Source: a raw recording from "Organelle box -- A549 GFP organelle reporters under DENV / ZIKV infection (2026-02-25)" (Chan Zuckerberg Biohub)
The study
Live A549 human lung adenocarcinoma cells, each well carrying one GFP-tagged organelle marker, were imaged in 3D every 6 h on a spinning-disk confocal in two uninfected wells, one Dengue-infected well and one Zika-infected well.

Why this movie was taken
It is one uninfected control field (well B5) of a collection made to compare organelles with and without infection; nobody chose it for what it shows. Left panel: GFP-GOLGA2, a Golgi apparatus marker, as a maximum projection that may not span the whole cell depth, shown with gamma 0.7 and fixed contrast; the brightest parts can saturate. Only a minority of cells on this plate appear to carry the tag. Right panel: label-free phase of the same field, one plane. 0.352 µm per pixel. Four frames, at 0, 6, 12 and 18 h after the first; filming began a few hours after virus was added to the infected wells. Cells can move, divide or detach unseen between frames. Bleaching, drift and focus were not corrected. Fields of one well may overlap and are not independent replicates.

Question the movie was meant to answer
Without virus, what do the GOLGA2 signal and the cells in phase look like over 18 h, and what, if anything, changes between frames?

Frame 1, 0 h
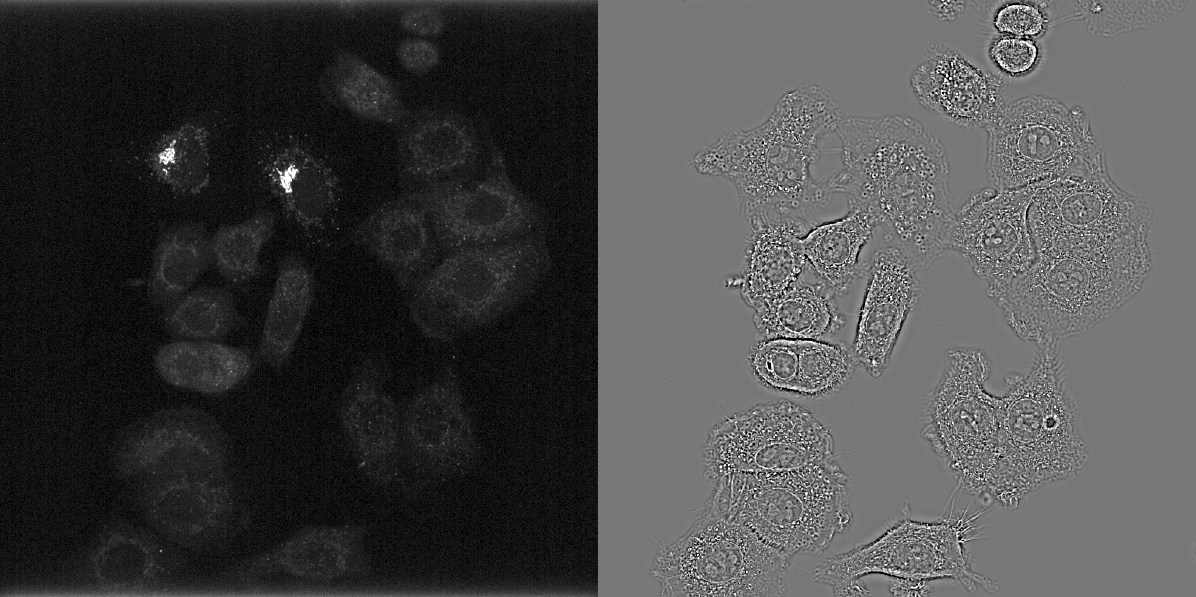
These A549 lung epithelial cells are a control for how a healthy Golgi looks over 18 h without virus. GOLGA2 (GM130) is a matrix protein on the cytoplasmic face of the cis-Golgi, where cargo arrives from the ER; with GRASP65 and p115 it helps tether incoming carriers and keep stacks joined in a ribbon. In other cells, dynein gathers that ribbon along microtubules near the centrosome, and mitotic kinases break it up before division. Dengue and Zika particles mature through this pathway, hence the need for an uninfected baseline.

Two cells clearly carry the tag. In each, GFP-GOLGA2 marks a compact, lumpy ribbon pressed against one side of a dark nucleus, as expected in interphase. Fine puncta scatter through the cytoplasm and around the nucleus; they could be peripheral cis-Golgi elements or ER-to-Golgi intermediates, though one marker cannot decide. The ribbons may be saturated, hiding their internal structure. The neighbours' faint haze, which spares many nuclei, is probably mostly autofluorescence, so their Golgi cannot be judged.

In phase, most cells are attached and spread in small islands, with visible nuclei and nucleoli. Two small, rounded cells pressed together at the upper edge are probably daughters of a recent division, suggesting the culture is proliferating.

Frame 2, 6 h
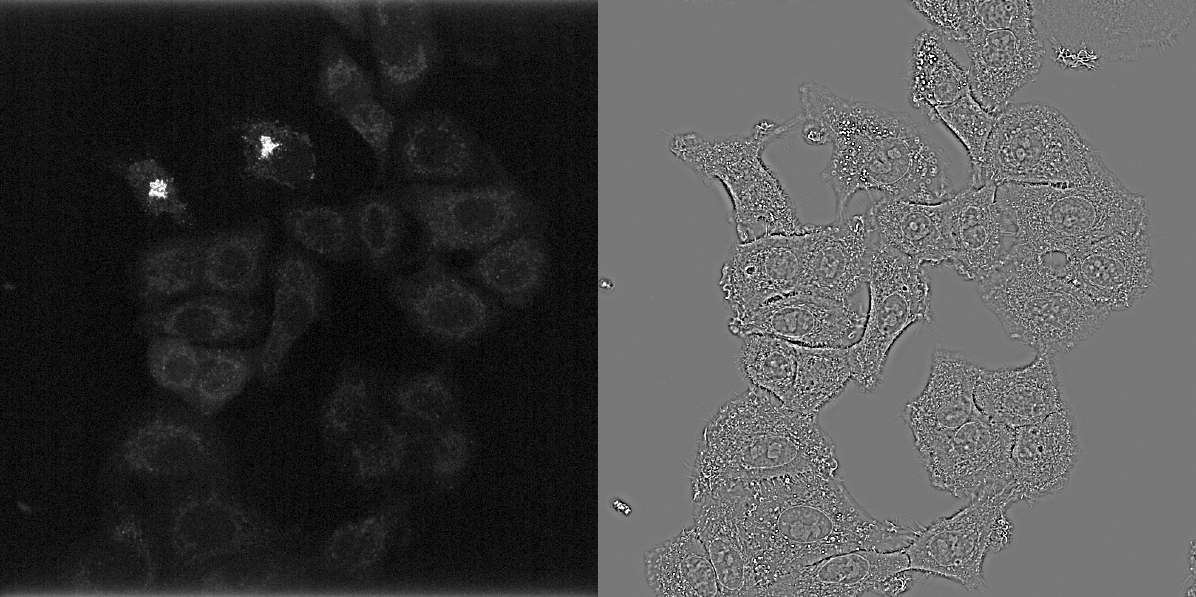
Uninfected cells keep dividing and crawling while their Golgi ribbons stay whole. Each tagged cell still holds one compact GFP-GOLGA2 ribbon; in the right-hand cell it remains against the same side of the nucleus, while the left-hand cell has narrowed and its nucleus is harder to place. The ribbons' outlines have changed as the cells migrated, probably because microtubules and dynein keep regathering Golgi membrane as the cell changes shape. Neither cell has an obvious tagged sister, so there is no sign of mitotic Golgi breakup and reassembly here, though a brief dispersal would be missed.

Scattered puncta are sparser in both tagged cells, falling to roughly half or fewer. Fewer peripheral elements, focus or bleaching could explain this.

Phase suggests several untagged cells divided: the lower-right pair is replaced by about four cells, and two small cells lie where one mottled cell sat below the rounded pair. At the near end of the right-hand island, one cell is replaced by two. The oval at the base of the left island already held two nuclei with a boundary between them at 0 h, so it was a pair of cells, probably recent daughters, and has now only flattened and spread. Spread cells also occupy the upper edge where the rounded pair lay, fitting daughters that reattached after division.

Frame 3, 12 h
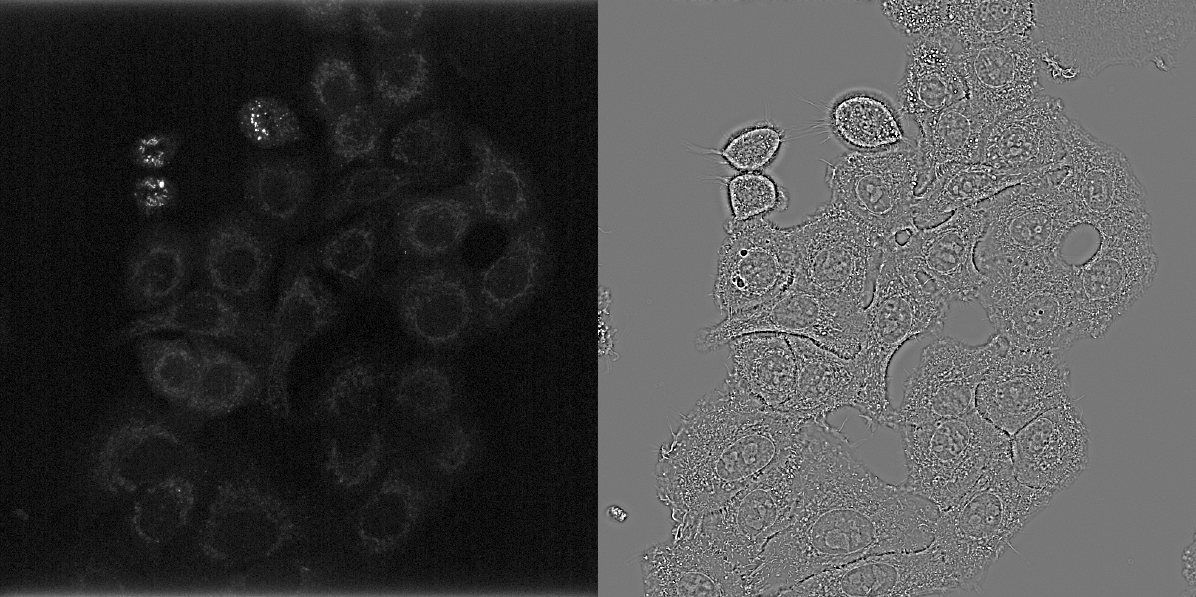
Both tagged lineages have now entered or passed through mitosis, so the Golgi breakup and reassembly missing earlier becomes visible in uninfected cells. The left-hand cell has been replaced by two adjoining, rounded, GFP-GOLGA2-positive cells, almost certainly its daughters. Each has inherited many short Golgi pieces, loosely grouped on opposite sides of a dark area, most clearly in the upper one, probably its re-forming nucleus. This fits late telophase or early G1, when membranes fuse again before a single ribbon is restored; in other cells, two Golgi clusters form on opposite sides of each daughter nucleus at this stage (PMC4679863).

The right-hand cell has rounded up and its ribbon has become discrete spots over a haze. The brightest spots lie in an arc toward one side, so the membrane is broken up but not evenly spread. Its smooth outline and thin retraction fibres favour mitosis over death, though chromosomes are not resolved. In mitosis, CDK1 phosphorylates GM130, and importin-alpha then binds it and blocks p115 while stacks disassemble (PMC6754406). The brightest pieces still saturate, but far less membrane is that bright and the summed signal has fallen. Dispersal probably explains much of this, since a maximum projection under-counts membrane spread through a rounded cell; bleaching may contribute.

Untagged neighbours remain spread and now pack more closely, narrowing the gaps between islands.

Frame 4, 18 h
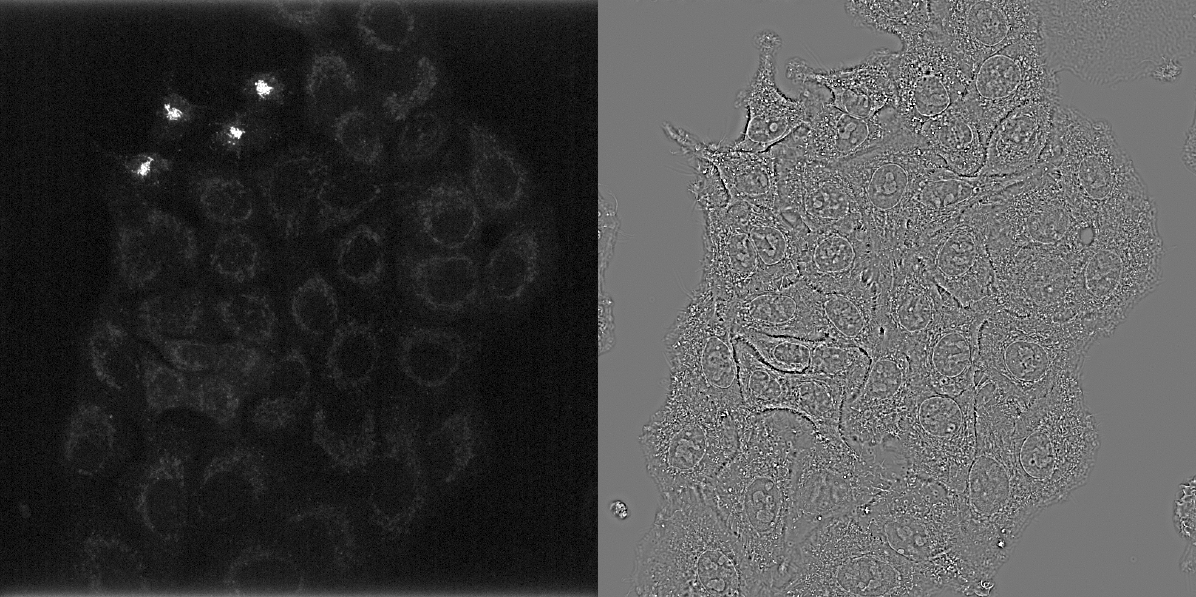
The tagged uninfected cells have finished division and rebuilt compact Golgis. Four GFP-GOLGA2-positive cells now stand where there were three. The simplest reading is that the rounded right-hand cell divided and the left-hand daughters persisted, supporting mitosis over death, although division itself fell between frames and individual identities are uncertain. In phase, cells at this site have flattened, each with a visible nucleus, and extended protrusions at the island's free edge.

Each tagged cell has gathered its scattered pieces into one bright, lumpy juxtanuclear cluster, with only a few outlying puncta. In the cell with the longest protrusion, the cluster lies between nucleus and protrusion, perhaps because the Golgi is orienting toward the migrating front. In other cells, PP2A dephosphorylates GM130 at mitotic exit, restoring p115 binding; NSF- and p97-driven fusion rebuilds cisternae (PMC4679863) while dynein draws membranes together. The summed signal has recovered even though the clusters saturate, which argues that dispersal, rather than irreversible bleaching, caused most of the 12 h drop, though new GFP-GOLGA2 may contribute.

Untagged cells have spread and closed most gaps between islands. Some probably divided too: about four nuclei now crowd the place of the close pair in the left part of the sheet. Golgi scattering in infected wells must therefore be separated from this normal, reversible mitotic scattering.

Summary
GM130 (GOLGA2) helps tether incoming carriers and link cis-Golgi stacks into a ribbon. In other cells, dynein holds that ribbon near the centrosome, and CDK1 phosphorylation of GM130 contributes to its mitotic disassembly. At 0 and 6 h, two tagged uninfected cells each kept one compact GFP-GOLGA2 ribbon while they moved and changed shape. By 12 h, one had been replaced by two adjoining, rounded, tagged cells, almost certainly daughters, each holding many short Golgi pieces. The other had rounded up, with its ribbon reduced to discrete spots over a haze, the brightest in an arc toward one side, probably in mitosis. By 18 h, four tagged cells had spread, each with one bright compact cluster, so the Golgi was rebuilt within about 6 h, probably by membrane fusion and dynein-driven gathering. Untagged cells also multiplied and spread, turning separate islands into a nearly continuous sheet; cell cover rose from roughly 40% to two thirds of the field. Neither cytokinesis nor the steps of Golgi reassembly were caught, because they fell between frames.

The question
The movie answers this partly. Without virus, tagged cells hold a compact juxtanuclear Golgi at 0, 6 and 18 h. At 12 h it is broken into pieces in all three tagged cells, which phase shows rounded, and the compact form returns at 18 h as those cells flatten. Phase also shows the islands filling in throughout, with no obvious widespread cell loss. The change is therefore clear, and mitosis explains it well, although chromosomes are unresolved and identities are inferred across 6 h gaps. Two starting cells cannot give a typical rate of scattering, and saturation and projection prevent reliable comparison of Golgi amount. Untagged cells tell us little about the Golgi.

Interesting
1. The two tagged cells began as neighbours and reached division within roughly one frame interval of each other (12 h). They may be sisters sharing cell-cycle timing; this is a guess, since chance could do the same with two cells. Lineage tracking from earlier, at 10 min intervals, with a FUCCI reporter would test it.

2. Scattered GFP-GOLGA2 puncta were plentiful at 0 h (about 50 to 65 per tagged cell), had already fallen to about 20 to 30 at 6 h, before either cell divided, and were sparse (about 10 per cell) around the rebuilt clusters at 18 h. Early G1 alone therefore cannot explain the loss; the elements may decline as cells approach division, but confidence is low because focus, bleaching and cell spreading differ. Full-depth stacks with ERGIC-53 staining and cell-cycle staging would help.

3. A small gap inside the right-hand island, absent at 0 h, was about 9 µm across at 6 h, a wider oval of about 16 by 11 µm at 12 h, and down to about 7 by 4 µm by 18 h. The opening and narrowing are fairly clear; the cause is not. At 6 h it lay at the end of a cell boundary where two cells had become three, so a recent division may have left a weak contact that neighbours pulled apart, then crawled or contracted to seal. Faster imaging with F-actin and E-cadherin markers, with Rac or myosin inhibition, could distinguish these.

